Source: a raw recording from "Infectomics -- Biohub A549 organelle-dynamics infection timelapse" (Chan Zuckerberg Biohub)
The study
A collection filming live A549 human lung adenocarcinoma cells carrying fluorescent organelle reporters, in 3D over time on the Mantis label-free and light-sheet microscope, uninfected or infected with Zika or dengue virus. For this marker the record lists 12 uninfected fields (wells B1, B4) and 12 dengue fields (B2, C4).

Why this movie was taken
It is one dengue field (MOI 5) of the set, not chosen for what it shows. Top: light-sheet fluorescence, green = SEC61B (endoplasmic reticulum). A viral sensor (magenta) is listed, but this well shows only background there, so its cells appear to lack it; nothing reports which cells are infected. Bottom: label-free phase of the same field, one plane. 50 frames, 26.6 min apart, about 3.5 to 25.24 h after infection (taking the archive's 'hours post perturbation' as the first frame); 0.182 µm per pixel. Fluorescence was not recorded in frame 47. The projection may not span the cells' whole depth; display is gamma 0.7 with fixed contrast, and bright parts can saturate. Bleaching, drift and focus are uncorrected. Fields of one well can overlap and are not independent replicates.

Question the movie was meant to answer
Do ER distribution and cell shape, behaviour or number change over this period after dengue virus addition, and do any changes differ from uninfected controls?

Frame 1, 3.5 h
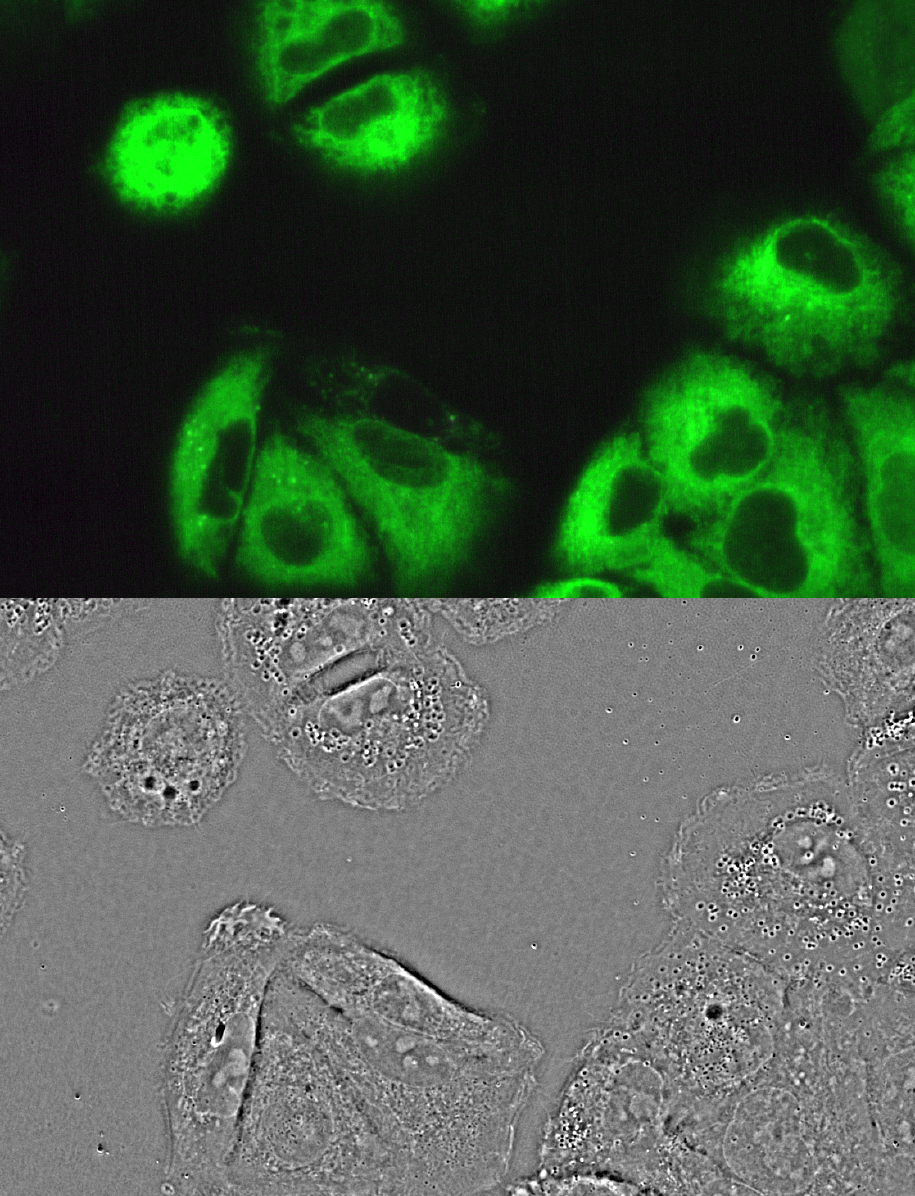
These A549 lung epithelial cells carry tagged SEC61B, a subunit of the translocon through which new proteins enter the ER, so the signal maps ER membrane, including the outer nuclear envelope. Dengue depends on this organelle: its RNA is translated there, and in other work its proteins fold ER membrane into replication vesicles and virions bud into the lumen. The experiment asks whether that takeover changes ER layout, cell shape or survival, but no sensor identifies infected cells here.

At 3.5 h the ER looks largely ordinary. In most cells it fills the cytoplasm, is densest beside the nucleus, outlines the nuclear envelope and thins toward the margin; in the isolated spread cell, phase shows a flat lamella reaching well beyond the bright ER. Cells vary: one in the lower left cluster has only dim, punctate signal, probably from low reporter expression, while a compact, rounded cell is very bright, perhaps because its ER is stacked in a thicker body, though it could be stressed or near division. Dark-rimmed granules around several nuclei are probably lipid droplets or vesicles. Several nuclei are indented or lobed already. Virus would probably still be entering or beginning translation, so these differences make a baseline rather than evidence of infection.

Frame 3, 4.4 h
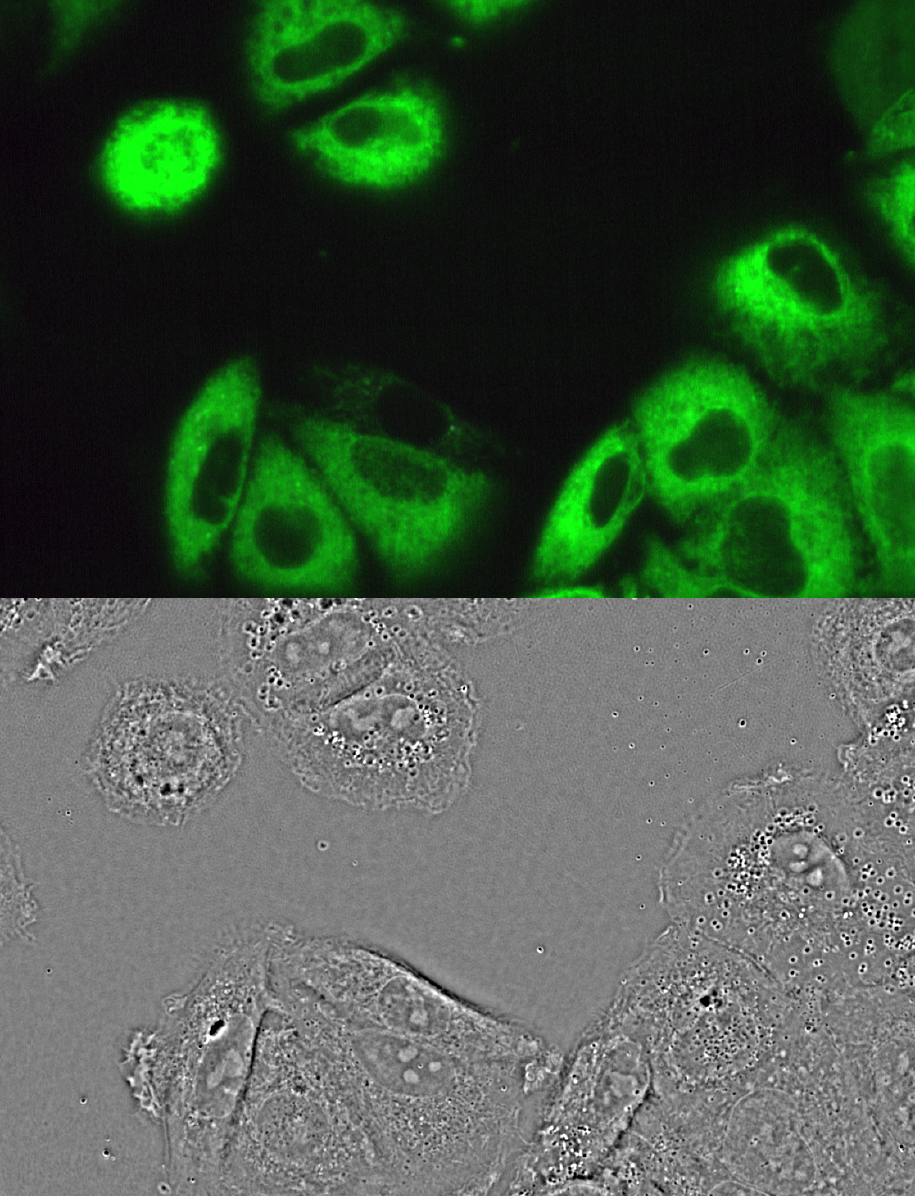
The cells are remodelling their edges and crawling, while the ER keeps its ordinary layout and follows each cell's shape. The outermost cell of the right-hand cluster changes most: its body and nucleus narrow and lengthen together, and by 4.4 h its margin has nearly closed the gap to the neighbouring cluster. ER still fills its cytoplasm and surrounds the nucleus, so this looks like cytoskeletal pulling or crowding by neighbours rather than ER collapse.

In the lower left cluster, the outer cell's ruffle is lost from its tip and a new one appears on its free flank, probably as actin assembly shifts to a new site. The lower cell of the upper pair briefly pushed ER into a small protrusion at 3.9 h, gone by 4.4 h.

The compact bright cell stays attached and shows no division. Such motility is common in uninfected A549 cells, so nothing here points to dengue; finer ER texture also varies with focus.

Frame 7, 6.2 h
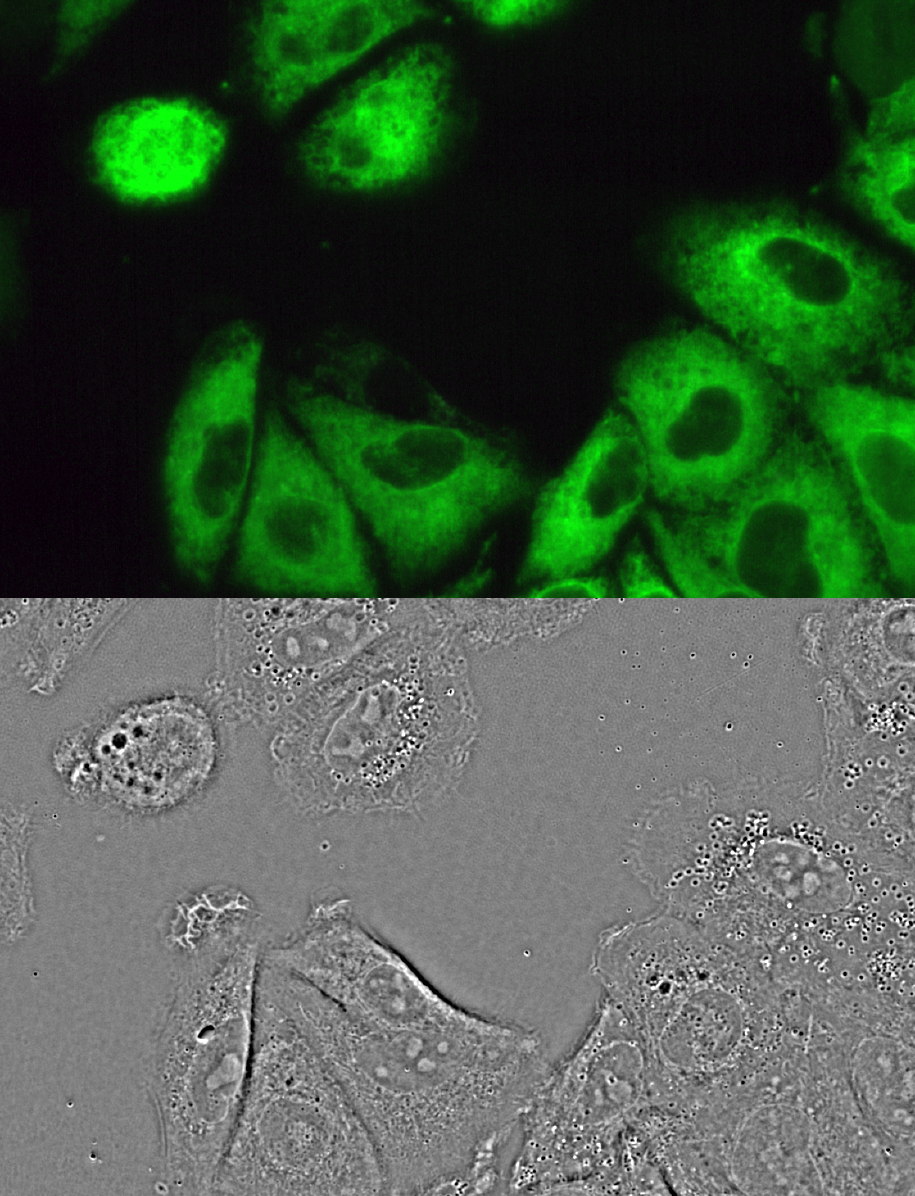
The cells are still exploring with short-lived ruffles, and some may be drinking in medium through them. In the right-hand cluster, the cell just below the large spread one throws up a ruffle at 5.3 to 5.7 h that has subsided by 6.2 h. Round ER-free holes show in its cytoplasm on that side, and the round dark bodies seen there in phase increase to several by 6.2 h. Some of these bodies may be new macropinosomes, but at least one dark body was present at 3.5 h and an ER-free hole at 3.9 h, before the ruffle, so ruffling cannot have made them all; lipid droplets or older vesicles would also exclude SEC61B. The compact bright cell becomes polarised too: it loses most of its surrounding skirt, ruffles on one flank and gathers larger dark vesicles there, adding to the three it already had, so it is motile rather than inert.

The large spread cell's ER loosens from its dense perinuclear mass and extends into the lamella, briefly reaching near the ruffling edge at 5.7 h, probably along microtubules. In the upper pair, the lower cell's nucleus reorients and its ER looks more open, partly perhaps from focus. None of this is specific to dengue.

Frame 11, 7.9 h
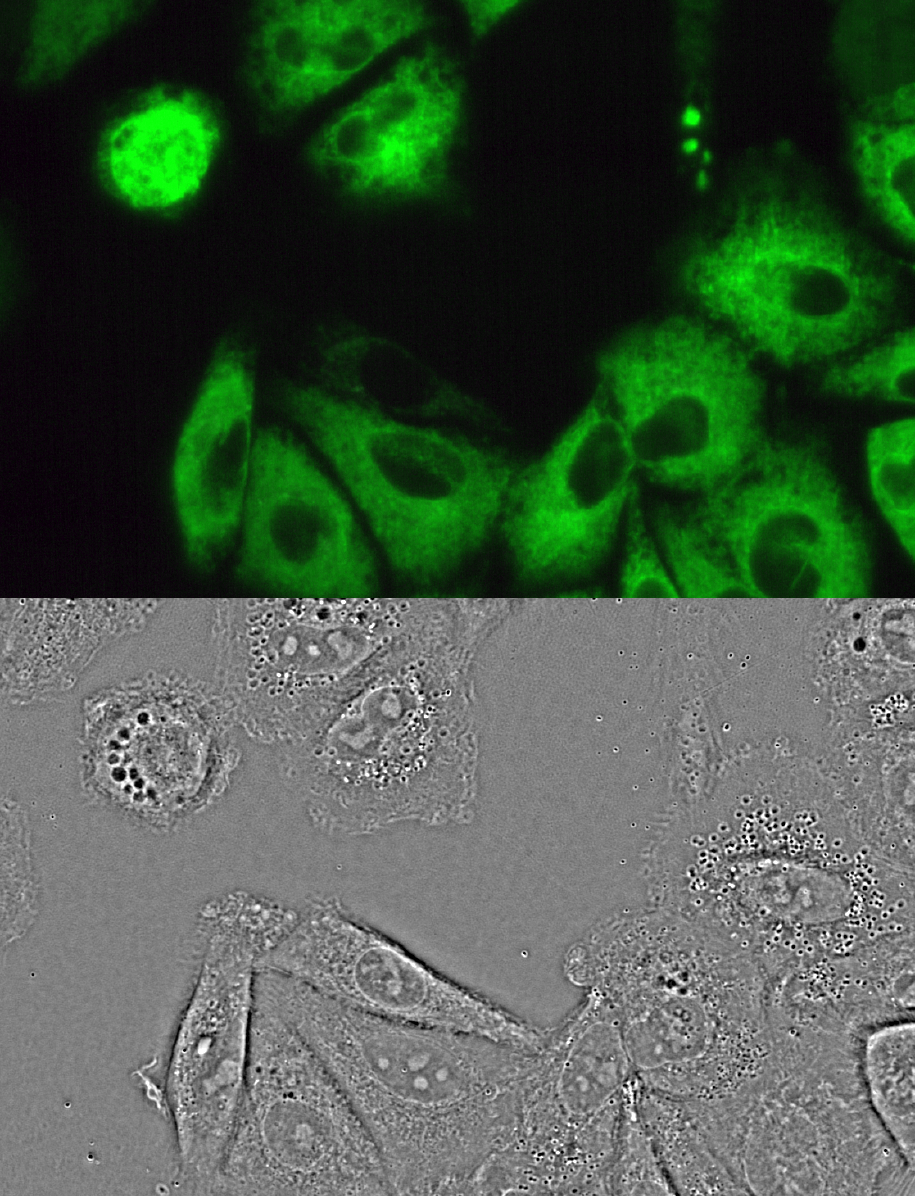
The large spread cell is polarising toward the open space: its lamella advances that way, ER extends behind it in radial strands, and its nucleus lags at the far side. The nucleus seems to shrink in the SEC61B signal but stays long in phase, so ER probably now overlies part of it. The cell below shifts its nucleus against its outer neighbour's, probably through cytoskeletal forces. Its largest ER-free hole peaks at 6.6 h and is gone from the SEC61B image by 7.9 h, yet a row of dark bodies stays beside the nucleus in phase. The hole could have shrunk, moved or left focus, so its loss does not separate macropinosomes from lipid droplets. The compact bright cell respreads a ruffled skirt all round while large vesicles gather in an arc beside its nucleus.

Between 7.5 and 7.9 h a cell at the right edge abruptly pulls in, leaving retraction fibres and a sharp, thick margin; this could be a lost adhesion, stress or pre-mitotic rounding. A thin process also enters the gap from above with intense SEC61B blobs, perhaps swollen or aggregated ER. Neither event identifies infection.

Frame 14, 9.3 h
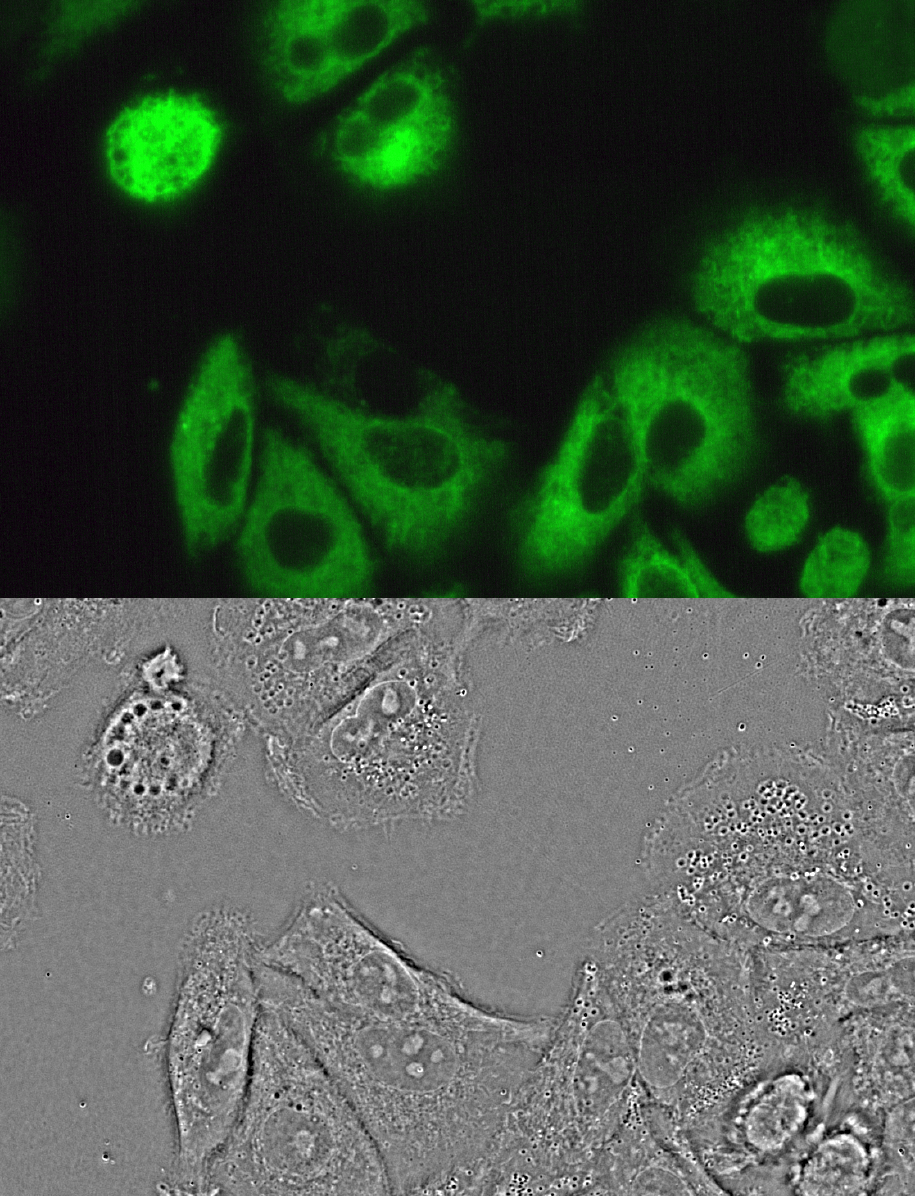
Two cells complete division in this interval. The right-edge cell that retracted at 7.9 h goes first: by 8.4 h two separate bodies stand in its place, the upper one a ring of ER around a small, streaked dark zone, probably reforming chromatin, and by 8.8 to 9.3 h both are respreading around dark, rounded nuclei. Its retraction was therefore most likely mitotic rounding rather than stress, though much of it lies outside the field.

The flat cell in the lower part of the right-hand cluster follows. It has an ER-streaked nucleus, probably envelope folds, at 7.9 to 8.4 h. By 8.8 h it is a sphere tethered by retraction fibres, its ER in bright patches around darker zones that may hold chromosomes or spindle. By 9.3 h two small, rounded daughters lie side by side, each filled with ER, so both inherited the organelle. These cells can still cycle and partition their ER, though their infection status is unknown.

The blob-bearing process leaves by 8.8 h. The large spread cell's nuclear outline now matches its long phase profile, supporting earlier ER overlap. Its vesicles gather ahead of the nucleus, toward the lamella. The compact bright cell briefly rounds at 8.8 h, then respreads without dividing, while its ruffle shifts around its margin.

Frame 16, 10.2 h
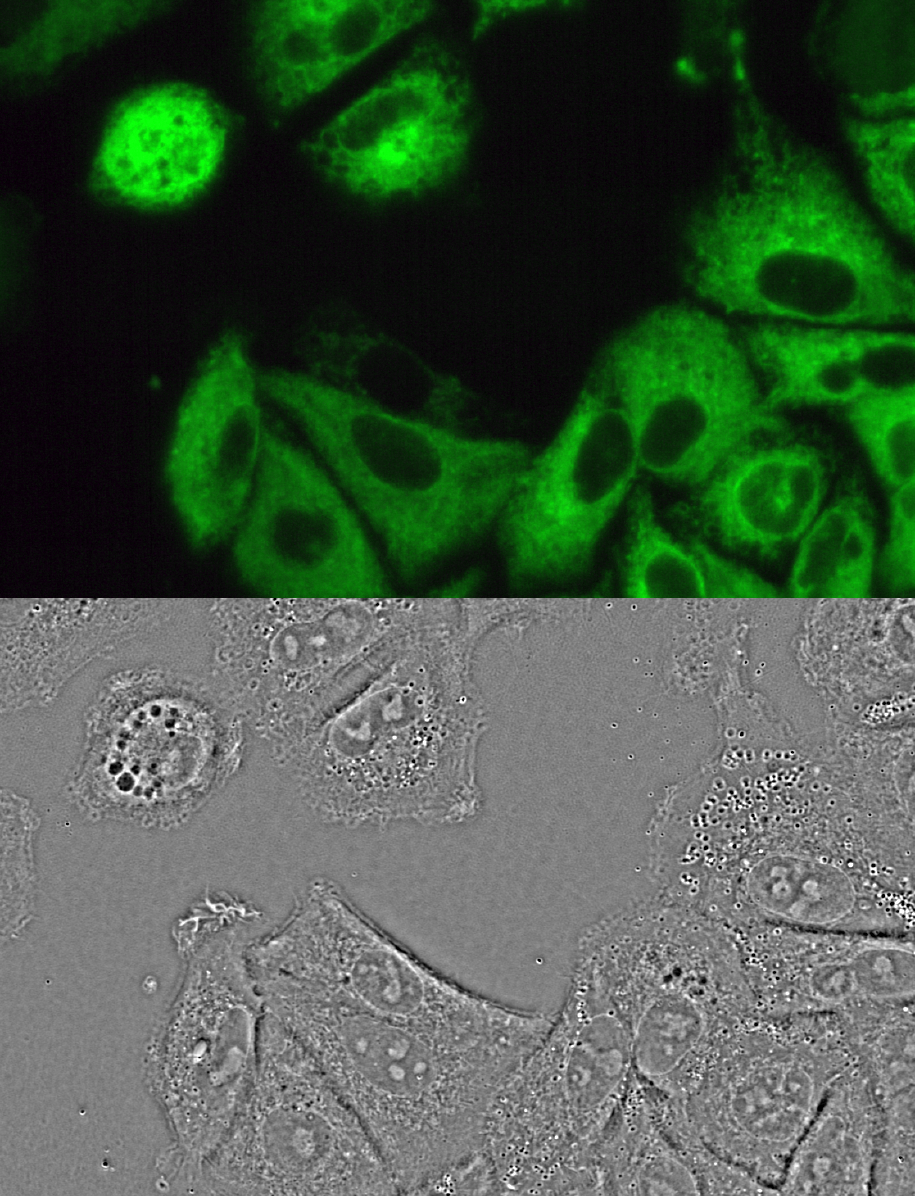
The two daughters leave mitosis and rebuild interphase architecture within about an hour. At 9.7 h they have flattened, and ER surrounds irregular dark patches, probably reforming nuclei. By 10.2 h, SEC61B draws a nuclear rim in each, reticular ER spreads outward, and phase shows nucleolus-like bodies. A bright streak crosses the larger daughter's nucleus, probably a fold of envelope or overlying ER; the mother had similar streaks before dividing. Respreading and nuclear rebuilding look normal, though infection status remains unknown.

The large spread cell now tapers toward the open space. A ruffle appears ahead of it at 9.7 h; by 10.2 h its ER reaches toward a process carrying bright blobs, probably the earlier visitor returning. Contact may be guiding this reshaping, but which cell owns the blobs is unclear.

The lower left cluster's outer cell moves its ruffle from flank to tip, while its inner neighbour's ER extends to the right-hand cluster. The compact bright cell spreads its ER, with larger ER-free holes matching its vesicles, perhaps through fusion.

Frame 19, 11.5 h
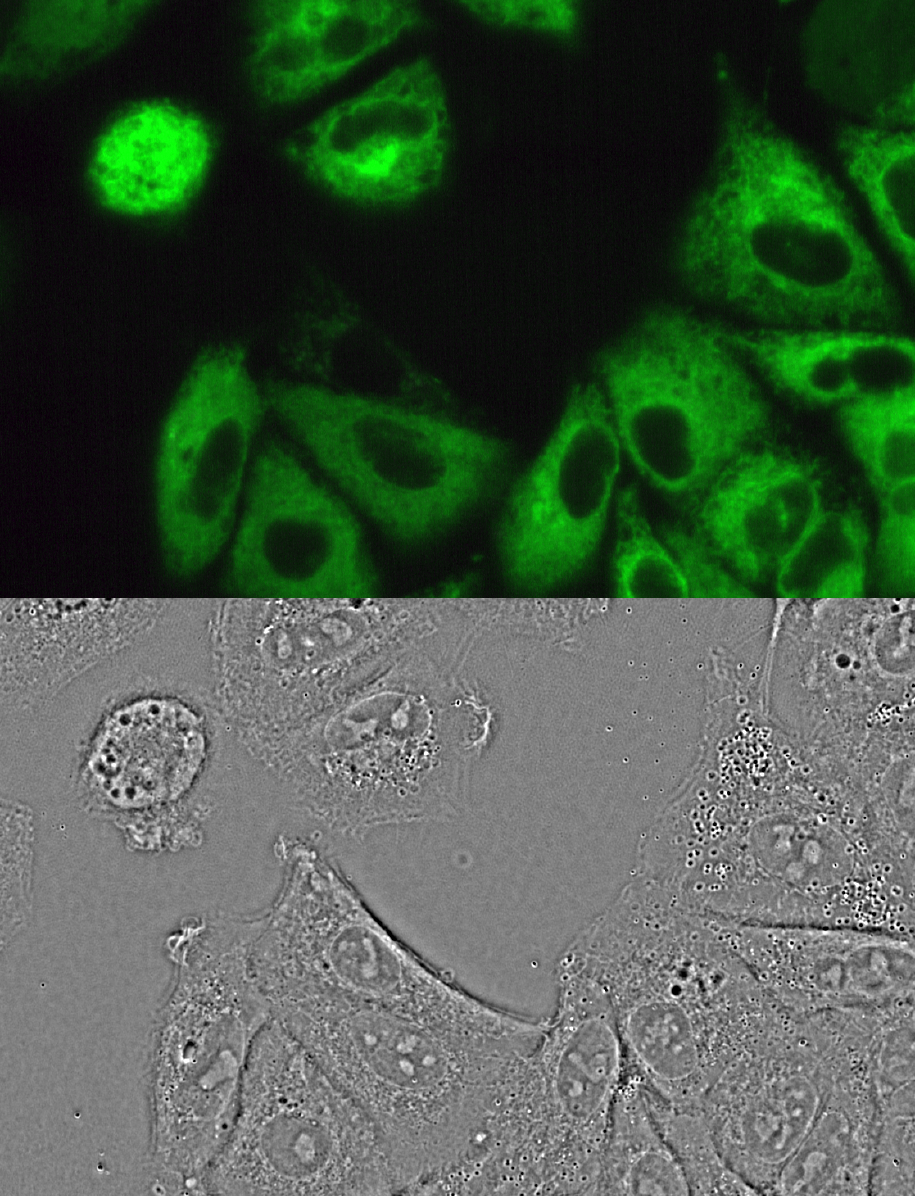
The large spread cell turns its polarity into a wedge. Its front narrows as vesicles funnel in, ER thickens between nucleus and front, and its nucleus tilts. By 11.0 h ER fills more space behind the nucleus, so the nucleus no longer hugs the rear margin; the nucleus's dent facing the dense ER may mark a centrosome-Golgi region. The visiting process withdraws, so contact was brief.

In the right-hand cluster, two nuclei pressed together at 10.2 h come apart by 11.0 h, when a cell boundary opens between them, and by 11.5 h the inner nucleus has a band of ER-bearing cytoplasm between it and its own margin, so the crowding was reversible. The larger daughter keeps its intranuclear streak throughout, which favours an envelope fold over passing ER.

The compact bright cell pulls in its skirt, leaving a ruffle on one side, and its large vesicles give way to smaller ones, perhaps partly through a focus change as it rounds. The dim-ER cell pushes a ruffling tip toward the upper pair beside its taut concave edge, probably an actin arc.

No collapse or death suggests dengue damage yet.

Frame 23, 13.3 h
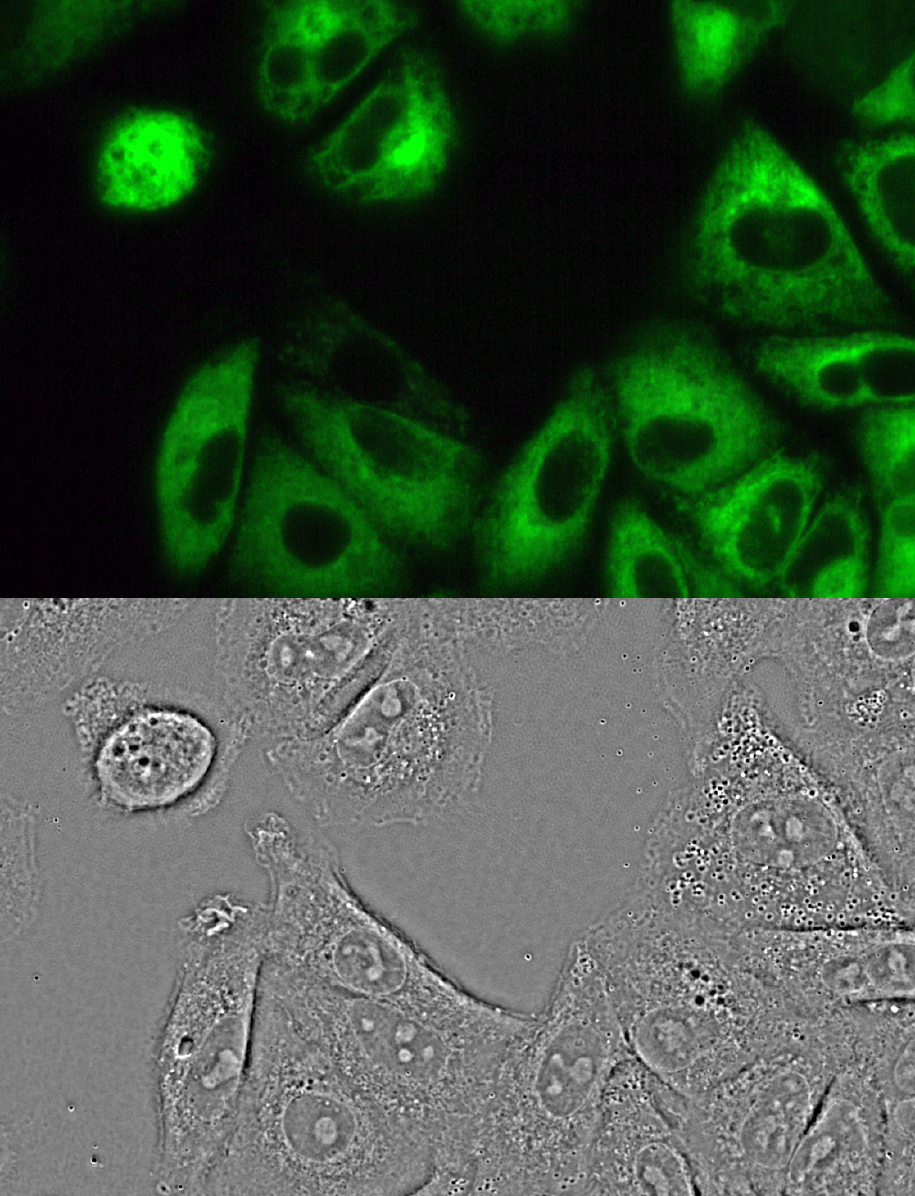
The large wedge-shaped cell is withdrawing its front and compacting instead of advancing further. ER leaves its narrow tip by 12.4 h and later retreats from its broad flank, brightening between the nucleus and front. Its vesicles, packed ahead of the nucleus at 11.5 h, spread along the flank, and its nucleus turns to lie across the cell. A neighbour with dense ER enters near the tip from about 12.4 h, so contact could be discouraging advance, though intrinsic repolarisation would look similar.

The cell below rotates its nucleus from upright to crosswise by 12.8 h while its ER layout stays intact, probably through cytoskeletal forces on the envelope. In the upper pair, the lower cell replaces its local ruffle with a broad lamella, and its dense ER mass shifts along the nucleus. The compact bright cell keeps relocating its ruffle, then becomes more oval.

The daughter's nuclear streak persists, further supporting an envelope fold. Without an infection readout, these reversible changes do not implicate dengue.

